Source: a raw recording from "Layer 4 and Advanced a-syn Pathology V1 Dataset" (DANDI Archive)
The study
Alpha-synuclein preformed fibrils, which seed Lewy-like aggregates, were injected into mouse primary visual cortex (V1). Neuronal calcium was then imaged in vivo, in layer 4 (Scnn1a-Cre:GCaMP8s mice, 3-6 months after injection) and at an advanced stage of pathology (Thy1-jRGECO1a mice, 11-13 months).

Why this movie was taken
It is one of many recordings, from live Scnn1a-Cre:GCaMP8s mouse 1461 at 3 months. The file does not say whether this mouse got fibrils or was a control. The run is labelled DG, read as drifting gratings; stimulus times are not stored. Two-photon imaging shows GCaMP8s, targeted mainly to layer 4 excitatory neurons; it brightens when they fire and does not label aggregates. Left: fluorescence, fixed contrast. Right: the same field as dF/F against each pixel's 30th percentile in this clip, 0% (black) to +108% (white), smoothed, dim pixels damped; fine speckle is noise and embossed edges are tissue motion. The clip is a 59.6 s excerpt of a longer run: 150 frames, 0.4 s apart, each averaging four raw frames (10 Hz), rigidly aligned (largest shift 3 px). No bleaching correction. Scale and depth not given; the picture may be rotated or mirrored.

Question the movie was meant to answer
During a visual stimulation run, which labelled V1 neurons change in calcium, when, and how are these changes distributed in space and time?

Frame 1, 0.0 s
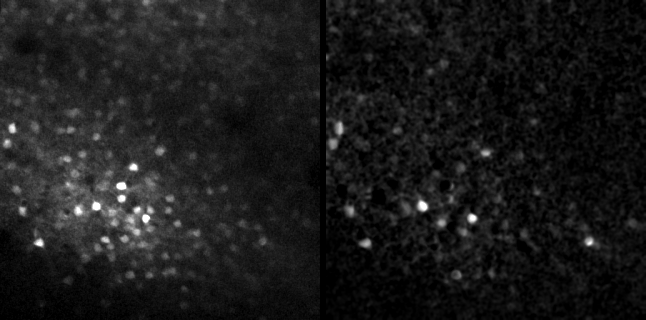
These are mainly layer 4 excitatory neurons of mouse V1, the cells that receive much of the thalamic input carrying signals from the eye and pass it on to layer 2/3. When such a neuron fires, calcium enters through voltage-gated channels, binds GCaMP8s and brightens the soma; the signal then decays over hundreds of milliseconds as calcium is cleared, so each 0.4 s frame blends several spikes. In healthy V1, many of these neurons prefer particular grating orientations, so a changing stimulus should recruit changing subsets. The wider study asks whether alpha-synuclein seeding disturbs this activity, but this mouse's treatment is unknown and aggregates are unlabelled.

The population is already sparsely active as the clip opens. Two somata within the densest labelled cluster, and a dim, isolated one well outside it, stand far above their own baselines, with about half a dozen others moderately raised, while most labelled neighbours stay near theirs. Two of the brightest cluster neurons show no dF/F rise, so their brightness probably reflects high indicator content or frequent firing that raises their baseline. The clustering itself may reflect a tilted plane crossing layer 4 or uneven expression. Without stimulus times, this firing could be grating-evoked or spontaneous.

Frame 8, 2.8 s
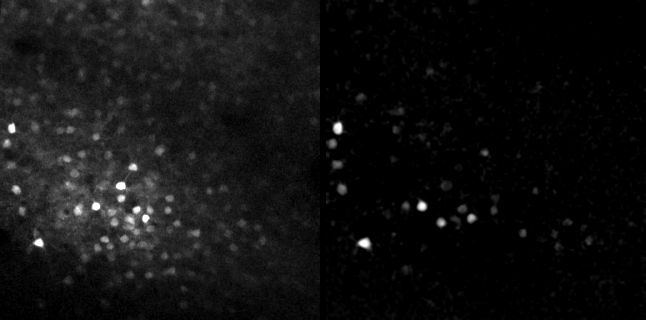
A brief, shared burst of activity builds through the labelled network, peaks at 1.6 s, then gives way to firing in a few cells. The neuropil across the densely labelled region brightens together with two somata at its margins, by about 15–20% against roughly 5% in sparsely labelled tissue, and is gone by 2.4 s. That diffuse signal probably comes from labelled dendrites and axons plus out-of-focus cells, so many inputs and outputs were likely active at once. A grating onset or a change in arousal would both fit; slight tissue motion at 1.6 s hints that the mouse moved and distorts fine detail there. At 2.4–2.8 s the diffuse signal falls below baseline even in sparse tissue, so shared activity may briefly undershoot.

The two marginal neurons then diverge: one fades steadily from 2.0 s, while the other stays high to 2.8 s, probably by continuing to fire. Its proximal processes brighten with the soma from 1.2 to 2.0 s, consistent with spikes invading its dendrites, and fade while the soma is still bright. One of the early cluster neurons stays strongly active throughout, the other weakens, and the isolated cell fades. A third marginal neuron climbs steadily and is brightest at 2.8 s, so recruitment is staggered.

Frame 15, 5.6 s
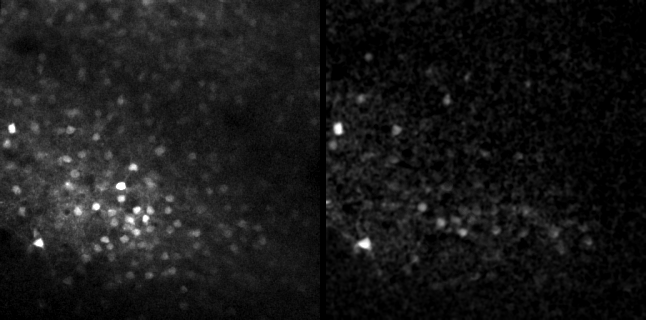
Activity narrows to two persistently active neurons while most of the earlier participants wind down. Two somata at the margin of the labelled cluster, including the one whose processes lit up earlier, stay at or near the top of the dF/F scale throughout. GCaMP8s would largely clear a single burst within this time, so both probably keep firing, although clipping hides changes in their rate. Within the cluster, one neuron peaks around 3.2–3.6 s and then declines. Two neighbours fade over about 2 s, slower than the indicator's decay, suggesting tapering spiking rather than an abrupt stop. Other marginal cells return toward baseline.

A few cells outside the dense cluster rise modestly and at different times: two from about 4.0 s, another by 5.6 s. A faint, diffuse rise over the cluster at 5.2–5.6 s could be weak neuropil activity, but it is far smaller than the first burst. Streaks beside a bright soma at 3.2–3.6 s look like tissue motion, not dendritic calcium. Changing stimulus drive or ongoing cortical activity could explain this turnover.

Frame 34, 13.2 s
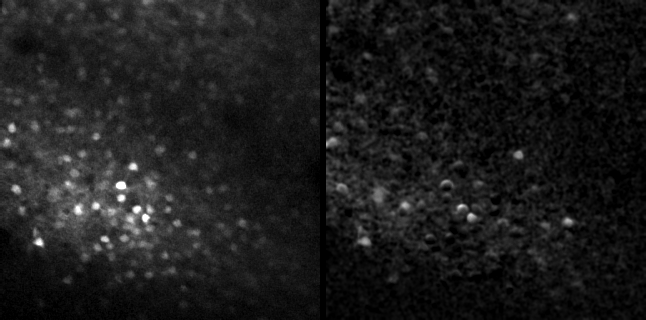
Activity passes from the two persistent marginal neurons to a different small set, with no return of the strong network-wide burst. A weak diffuse rise at 6.0 s coincides with a flash in one lower-cluster neuron that halves within a second, as a short burst would. One of the two marginal neurons stays near the top of the dF/F scale through 8.0 s, then falls by 10.8 s and is close to baseline at 13.2 s, as if its sustained firing tapered off. The other, whose processes lit up earlier, dims by 8.0 s and then jumps back within one frame at 9.2 s with its processes bright again. Those processes have faded by 10.4 s while the soma stays bright and the tissue in register, which suggests a separate firing bout whose dendritic calcium clears or wanes before the somatic signal.

One cluster neuron, raised from 6.8 s, peaks around 10–10.8 s and remains active. A far-flank neuron peaks at 8.4–8.8 s, and an isolated neuron outside the cluster becomes prominent by 10.8 s and stays up, so recruitment is spatially scattered. Weak diffuse rises around 8.8–9.6 s hint at shared drive, from a grating or internal state. At 13.2 s, crescents on several somata mark tissue motion, so they cannot be read as new firing.

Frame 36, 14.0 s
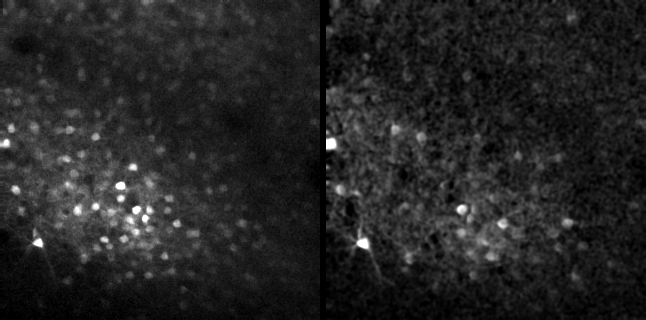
A second, shared rise in activity begins, recruiting several neurons strongly and many others weakly. One marginal soma reaches the top of the dF/F scale at 13.6 s. The neuron whose processes lit up earlier follows by 14.0 s, jumping within one frame, with several thin processes bright, one running several soma diameters away from the cluster. This probably reflects a burst of spikes that invade the dendrites and open calcium channels there, though 0.4 s sampling cannot show whether soma or dendrite led. The brightening fills whole somata and processes, unlike the motion crescents at 13.2 s.

Neuropil and several cluster and upper-margin somata also rise by 14.0 s, consistent with common input from a grating or an arousal change. Labelled tissue gains 20–24% and sparse tissue 12–18%, so the diffuse change is broad, with only part of it specific to the densely labelled region. Recruitment remains selective: one cluster neuron, silent just before, climbs close to the top of the scale as a filled soma, while its immediate neighbour and the isolated neuron outside the cluster decline. Shared drive therefore seems to switch the active subset rather than excite every cell equally.

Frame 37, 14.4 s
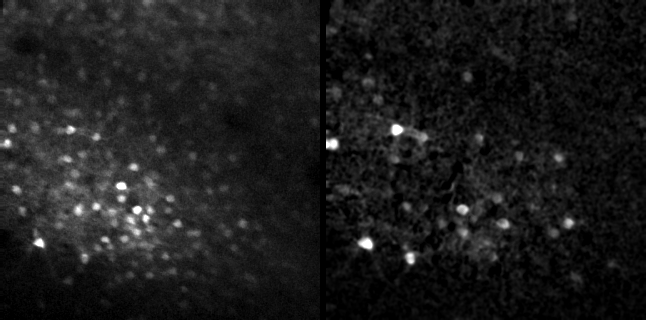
The shared rise breaks up into strong firing in a few neurons, as recruitment passes to new cells while the diffuse signal subsides. An upper-margin neuron, only moderately raised at 14.0 s, reaches the top of the dF/F scale within one frame. A band brightens between it and its neighbour, probably a dendrite carrying spike-driven calcium, though adjacency does not show a synaptic connection. A neuron below the cluster also rises sharply, and a few dim cells farther out brighten modestly.

The neuron with bright processes keeps a saturated soma, but those processes and the surrounding neuropil fade. Thin dendrites can clear calcium faster than a soma, so waning input and a shorter dendritic signal would fit. Slight tissue motion, seen as a dark streak with a bright edge in the cluster, could also have moved the processes out of focus. The strongly active cluster neuron persists, so new firing overlaps with ongoing activity.

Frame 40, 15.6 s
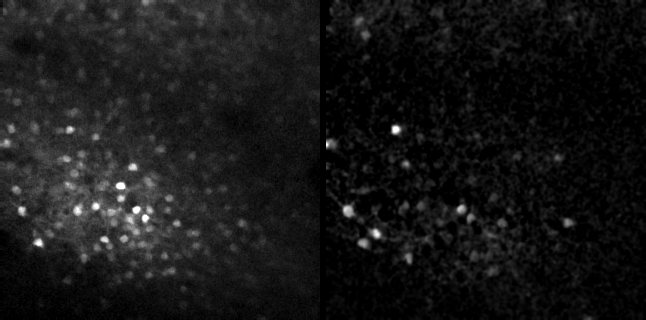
Firing shifts to two new neurons on the cluster's lower-left margin as the previous burst winds down. One, immediately beside the neuron with bright processes, begins to rise at 14.8 s and is strong by 15.2 s. A thin process running from it toward the cluster, and another at a right angle, brighten over the same period, probably dendrites invaded by spikes, although tissue motion at 14.8–15.2 s adds similar streaks. The second climbs more slowly and is brightest at 15.6 s, also with a thin process.

Meanwhile, the original process-bearing neuron and the cell below the cluster fade over about a second, consistent with slowed or stopped firing while calcium clears. The upper-margin neuron stays near the top of the dF/F scale, probably still firing, though its adjoining band is gone. The persistent cluster neuron weakens only by 15.6 s. Neighbours thus follow opposite courses, perhaps because their stimulus preferences or inputs differ; two distant cells also rise modestly at 15.6 s.

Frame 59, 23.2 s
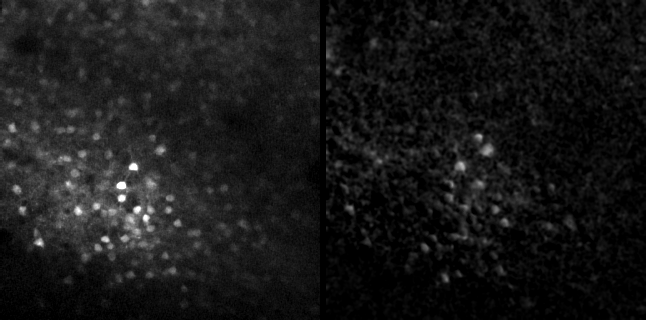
The population moves from strong firing in a few cells to weaker, scattered activity. An upper-cluster neuron flashes at 16.0 s and fades within about a second, as a short burst would. A second cluster neuron, only moderately raised at 15.6 s, is near the top of the dF/F scale from 16.4 to 17.6 s, while the previously persistent neuron beside it fades; it then declines to near baseline by 20.8 s. A far-flank neuron is also strong at 16.0–16.8 s. Neuropil rises over the lower cluster at 16.0–16.8 s, which hints at brief shared drive, but ring-like edges at 18.0 s are tissue motion.

The upper-margin neuron holds its peak to 16.8 s, then declines over several seconds, probably through tapering spikes, since GCaMP8s clears faster. From 18.8 to 20.4 s the diffuse signal is below baseline across the whole field. Two lower-margin neurons nevertheless become prominent by 20.8 s and weaken afterwards. A neuron at the cluster's upper edge stays moderately raised from 19.2 to 23.2 s, joined by two neighbours at 22.0–23.2 s. By then no cell approaches the scale's top, so drive is probably lower, perhaps between gratings or in a quieter state.

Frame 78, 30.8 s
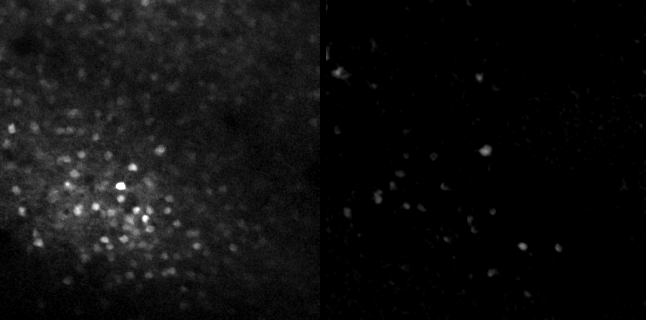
Firing settles into two neurons with long, overlapping active periods, interrupted by one brief shared flash in the cluster. A neuron on the sparsely labelled flank, near baseline at 24.4 s, is strongly raised by 25.6 s, stays near the top of the dF/F scale from 26.4 to 29.2 s, then weakens. That plateau outlasts GCaMP8s decay from one burst, so repeated spiking probably sustains it. At 26.0 s two cluster neurons that were strongly active as the clip opened jump together to well above baseline and fade over about a second and a half, alongside a faint neuropil rise, which suggests weak shared input, whether visual or internal.

The three neurons at the cluster's upper edge now separate: one fades by 25.6 s, another declines gradually to near baseline by 30.0 s, while the third stays active and peaks around 30.0 s. A left-margin neuron peaks near 28.8 s, and a distant soma stays moderately raised.

From 30.4 s the diffuse signal falls about a tenth across the whole field, even where labelling is sparse. Quiet somata lose less and stay in register, so dimmer illumination is unlikely. A shared lull in neuropil activity, in and out of focus, would fit: neuropil in V1 fluctuates coherently over long distances (PMC5519560, layer 2/3). A small focal shift is not excluded.

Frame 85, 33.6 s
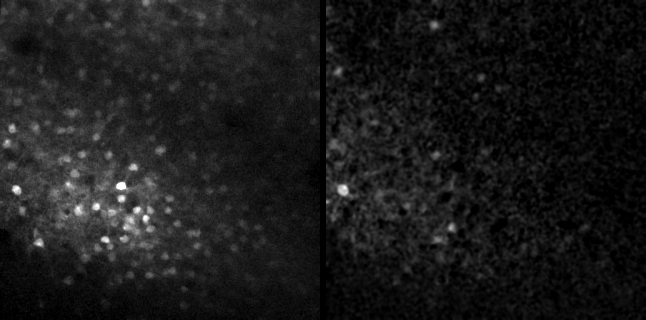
One of the marginal neurons that fired with the first burst fires strongly again as diffuse signal returns to the labelled region, while the last long-active upper-edge cell winds down. That upper-edge cell fades gradually from 30.8 s and is low by 33.6 s, consistent with tapering spikes. An upper-margin neuron takes the opposite course, rising from 31.2 s, peaking at 32.4–32.8 s and then weakening. The left-margin neuron, silent until 32.8 s, is raised by 33.2 s and much brighter at 33.6 s, filling its whole soma, as expected from a spike burst. A distant soma and a lower cluster neuron also rise modestly.

The diffuse signal is lowest at 31.6 s and then recovers everywhere, including where labelling is sparse. The field stays in register through the low point and quiet somata lose less than the background, so a widespread lull and recovery of neuropil activity fits at least as well as a focus shift. At 33.2–33.6 s the rise is largest around the firing marginal neuron, about 10–16% against 2–7% in sparse tissue, probably because local neuropil shares its drive, visual or internal. Crescents on cluster somata at 32.0 and 33.2 s are motion, not firing.

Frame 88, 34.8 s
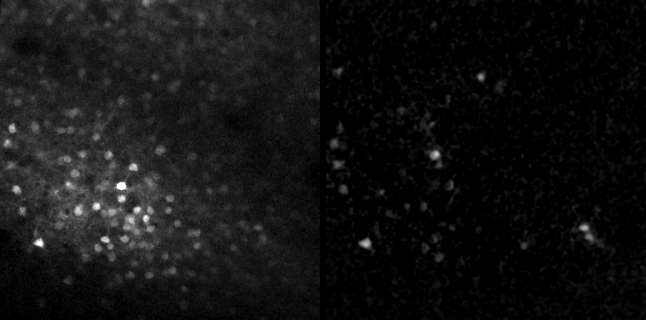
The process-bearing neuron at the lower-left margin fires a strong, brief burst, and activity then moves to scattered cells as the diffuse signal subsides. Its soma jumps from near baseline to near the top of the dF/F scale by 34.0 s, with several processes bright, one extending away from the cluster. By 34.4 s the soma is still bright but the processes have largely faded, and by 34.8 s the soma is dimming too. This repeats the order seen in its earlier bouts, including one around 10 s when the tissue was still, and fits spikes invading dendrites that clear calcium faster than the soma, although slight motion at 34.4 s contributes here.

The left-margin neuron that led the diffuse rise winds down over the same second. An upper-margin neuron and an isolated cell beyond the cluster instead build through 34.8 s, as do two adjacent neurons on the far, sparsely labelled side, one leading the other. The staggered rises follow the diffuse signal's peak, so cell-specific inputs or stimulus preferences probably shape their timing more than one synchronous drive.

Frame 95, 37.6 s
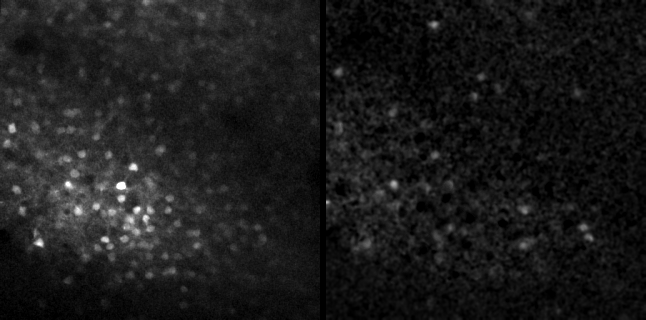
Firing passes from the upper-margin neuron to a neuron on the cluster's left side, while the diffuse signal slowly returns. The upper-margin neuron, in its second bout after the one near 32.8 s, stays strongly raised through 36.4 s, then declines steadily by 37.6 s. The left-side neuron rises by 35.6 s, peaks around 36.8 s and is only beginning to fade. Each outlasts a single brief burst, so repeated spiking probably sustains them. The lower-left neuron winds down slowly and the adjacent far-side pair stays moderately raised, while the flank neuron that held a plateau at 26–29 s fires a weaker second bout, peaking around 36.8 s. A far isolated soma appears by 36.8 s.

A thin branched band within the cluster brightens from 36.0 to 37.2 s, probably dendritic calcium, though its parent soma is unclear. By 37.6 s the diffuse rise is nearly even across the field, about 7–11% over labelled tissue and 5–10% where labelling is sparse, and several somata stay dark within it. Widespread neuropil activity around quiet cells would fit, but nothing here ties it to the densely labelled region in particular.

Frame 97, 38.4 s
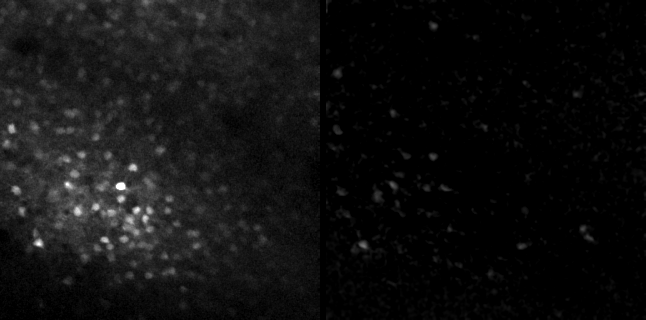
The network shows no new strong burst; the neurons active earlier mostly wind down, and the diffuse signal collapses within 0.8 s across the whole field, including sparsely labelled tissue. Many somata gain similarly oriented crescents at 38.4 s, which mark a small brain movement. That movement does not obviously explain the dimming, because the fine pattern of the field still matches its usual appearance closely and quiet somata lose less than the background. A shared drop in neuropil activity is therefore a reasonable reading, with some focal contribution possible.

Against that falling background, the left-side cluster neuron continues to fade, consistent with tapering spikes. The lower-left marginal neuron instead holds its signal and is among the strongest at 38.4 s, so it probably still fires weakly. A soma beside the left-side neuron becomes clearer at 38.0 s, perhaps through modest recruitment. The far-side pair and the far isolated soma dim, some of it because the diffuse light around them falls, so this cannot be attributed wholly to reduced firing.

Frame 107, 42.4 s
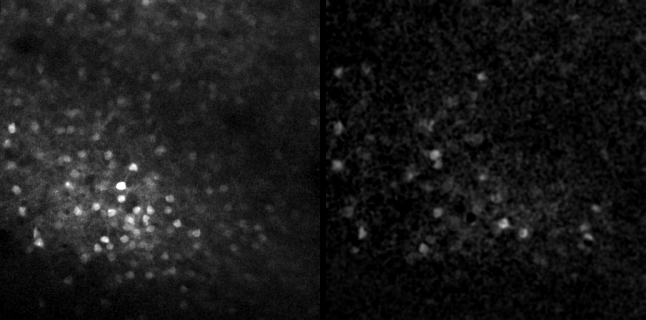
The network recovers from its quiet spell and enters a phase of scattered, moderate recruitment rather than one strong burst. The diffuse signal reaches its minimum at 39.2 s, when the tissue is back in register, and climbs everywhere afterwards, as a field-wide lull in neuropil activity would; a slow focal drift cannot be ruled out. One left-side cluster neuron brightens across its whole soma at 39.6 s, against that low background, and has faded by 40.8 s, consistent with a brief spike burst.

The upper-margin neuron that fired near 32.8 and 36 s then rises again at 40.4 s with thin processes, dims, and returns by 42.4 s alongside its neighbour, so it keeps firing in separate bouts. A neuron below the cluster stays active from 40.8 to 41.6 s, then fades. A slender labelled body just above the process-bearing marginal soma peaks at 41.6–42.0 s while that soma itself stays at baseline, so it is probably a separate neighbouring cell. Two adjacent neurons at the flank-side edge of the cluster become strongest at 42.4 s.

The diffuse patch over the lower cluster at 41.6 s could include neuropil activity, but one soma there stays dark, so any shared drive leaves some cells quiet.

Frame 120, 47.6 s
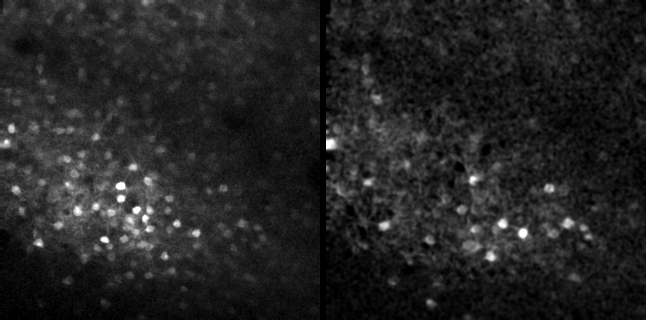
Activity moves from a single upper-margin neuron to a group on the flank side, followed by broad recruitment as the diffuse signal climbs in two steps. The upper-margin neuron that returned at 42.4 s reaches the top of the dF/F scale at 44.0–44.8 s, while its neighbour stays only moderately raised. It then falls steadily to a faint signal by 46.8 s, as expected if a spike train ended. One of the marginal neurons that fired persistently in the first 10 s is active again from 42.4 s, peaking at 44.8 s.

The first diffuse step, at 45.2–46.0 s, reaches about 15% over labelled tissue and 10% or less in most sparse tissue, so neuropil driven by shared visual or internal input is a good fit. Two marginal neurons flash with it. The flank-side neurons that were strongest at 42.4 s wind down by 44.0 s and now return: one, with an adjacent soma, jumps by 45.6 s; the other overtakes it and holds the scale's top by 47.2–47.6 s. Sparse-flank cells and a soma at the field's edge also strengthen.

The second step, at 47.6 s, is broader, about 20% over labelled and 12–16% over sparse tissue. Two upper-margin somata drop below baseline, so a focal contribution is possible and some newly bright somata may have moved into focus.

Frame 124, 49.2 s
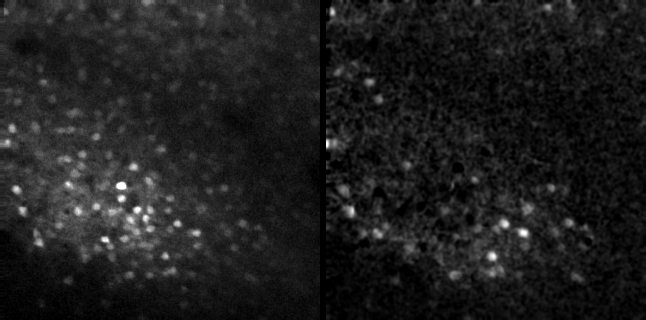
The broadest recruitment of the clip so far peaks at 48.0–48.4 s, then winds down as firing passes between two neighbours at the opposite margin. Two flank-side neurons and a third at the cluster's lower edge are all near the top of the dF/F scale, with an upper-cluster neuron and a marginal neuron that also joined the earlier shared rises. The diffuse signal is highest around the flank-side group, which fits active local neuropil, perhaps because these cells share input, but sparse tissue stays raised by 11–16% through 48.8 s, so the drive or a focal change reaches well beyond it. By 49.2 s the flank-side cells are somewhat dimmer but still strongly raised.

On the opposite margin, the neuron that fired with the diffuse rises at 1.6 and 33.6 s jumps by 48.0 s, peaks at 48.4 s and fades, while the neuron just below it lights up at 48.8 s and outlasts it. That repeated coupling suggests the first cell is readily recruited by whatever drives the shared rises. Two outlying neurons beyond the cluster rise and fall together over 48.0–48.8 s, suggesting brief common drive. Crescents and streaks within the cluster at 48.8–49.2 s mark motion, which probably deepens the dark somata.

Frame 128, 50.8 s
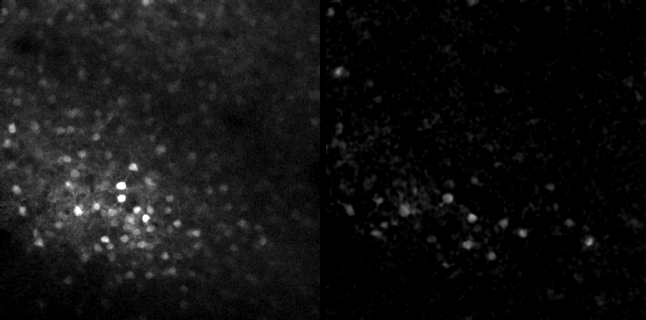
Activity moves from the flank-side group back into the dense cluster, where several neurons begin firing moderately. The lower-edge neuron is near the top of the dF/F scale again at 49.6 s; it then fades alongside the two flank-side neurons over about a second. A neighbouring flank soma peaks at 49.6 s and is faint by 50.8 s.

In the cluster, two somata and a third nearer its lower edge strengthen by 50.4 s. A left-side neuron stands out by 50.8 s, with a diffuse halo that may be local neuropil or dendrites. Dark somata and crescents at 49.6–50.0 s mark motion, so refocusing could contribute to these rises. Yet whole somata stay raised at 50.8 s while the background drops field-wide and the tissue is in register, which favours real firing in them. The field-wide drop itself leaves soma contrast intact, so it looks more like neuropil activity subsiding after the shared peak than a loss of light. The far-flank neuron that was active as the clip opened fires again from 50.0 s and persists, so recruitment remains spatially scattered.

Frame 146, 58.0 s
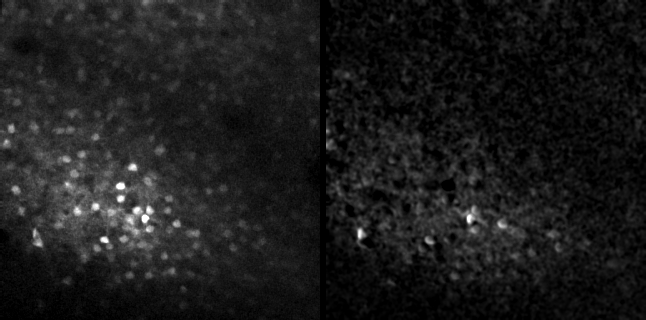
One of the cluster's brightest neurons carries most of the strong activity early on, then its firing tapers and a different small set is recruited. Already moderately raised at 50.8 s, its soma jumps to near the top of the dF/F scale at 52.4 s, holds there to 53.2 s and is faint by 54.4 s. This probably reflects repeated spiking, and shows that a bright baseline here does not mean a calcium signal that cannot change. A left-side neuron is briefly active at 51.2–51.6 s; the other cluster cells mostly fade.

The diffuse signal is low across the field from 54.4 to 56.4 s, most deeply over the cluster, with small residual movement, so a lull in neuropil activity and tissue motion probably both contribute. By 56.4–56.8 s a neuron below the cluster rises, with an adjacent lower-cluster pair and the slender labelled body above the process-bearing soma. By 58.0 s the first has faded, while the cluster neuron that peaked near 17 s is strong again beside the returning diffuse signal, which exceeds that in sparse tissue and fits shared drive to the neuropil.

The slender body fills steadily to 58.0 s while the soma beneath it darkens. Its altered outline suggests motion or refocusing, which may exaggerate its apparent firing.

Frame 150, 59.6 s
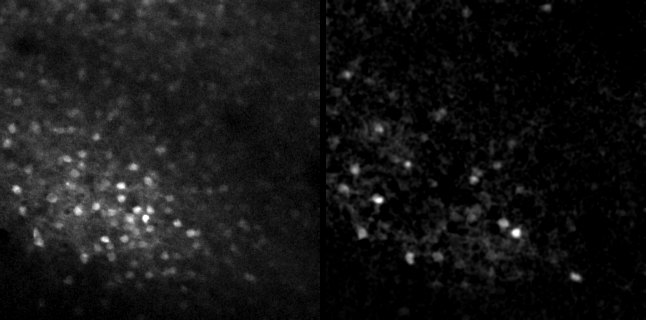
The clip ends with another brief, shared rise that leaves scattered neurons firing. At 58.4 s the diffuse signal peaks at about 15–17% over labelled tissue against 7% where labelling is sparse, while somata on both margins, within the cluster and on the far flank brighten together, which fits common visual or internal drive. The left-margin neuron that joined the rises at 1.6, 33.6 and 48.4 s jumps with this one too, reaches the top of the dF/F scale at 58.8 s, then fades within 0.8 s, consistent with a short spike burst. By 58.8 s the diffuse signal has partly subsided.

Other cells follow their own courses. On the flank side, the first soma to rise is one of the pair active at 48 s; it weakens while a cell immediately beside the other member of that pair climbs to near the scale's top by 59.2–59.6 s. A left-side neuron also builds from 58.8 s, and the far-flank cell slowly declines. Cell-specific inputs probably outlast the shared drive.

Crescents at 59.2 s mark motion, yet these somata stay filled afterwards. The slender lower-left body fades over 0.8 s after 58.0 s and is bright again at 59.6 s; short bursts or small focal shifts could each produce this, so its firing remains uncertain.

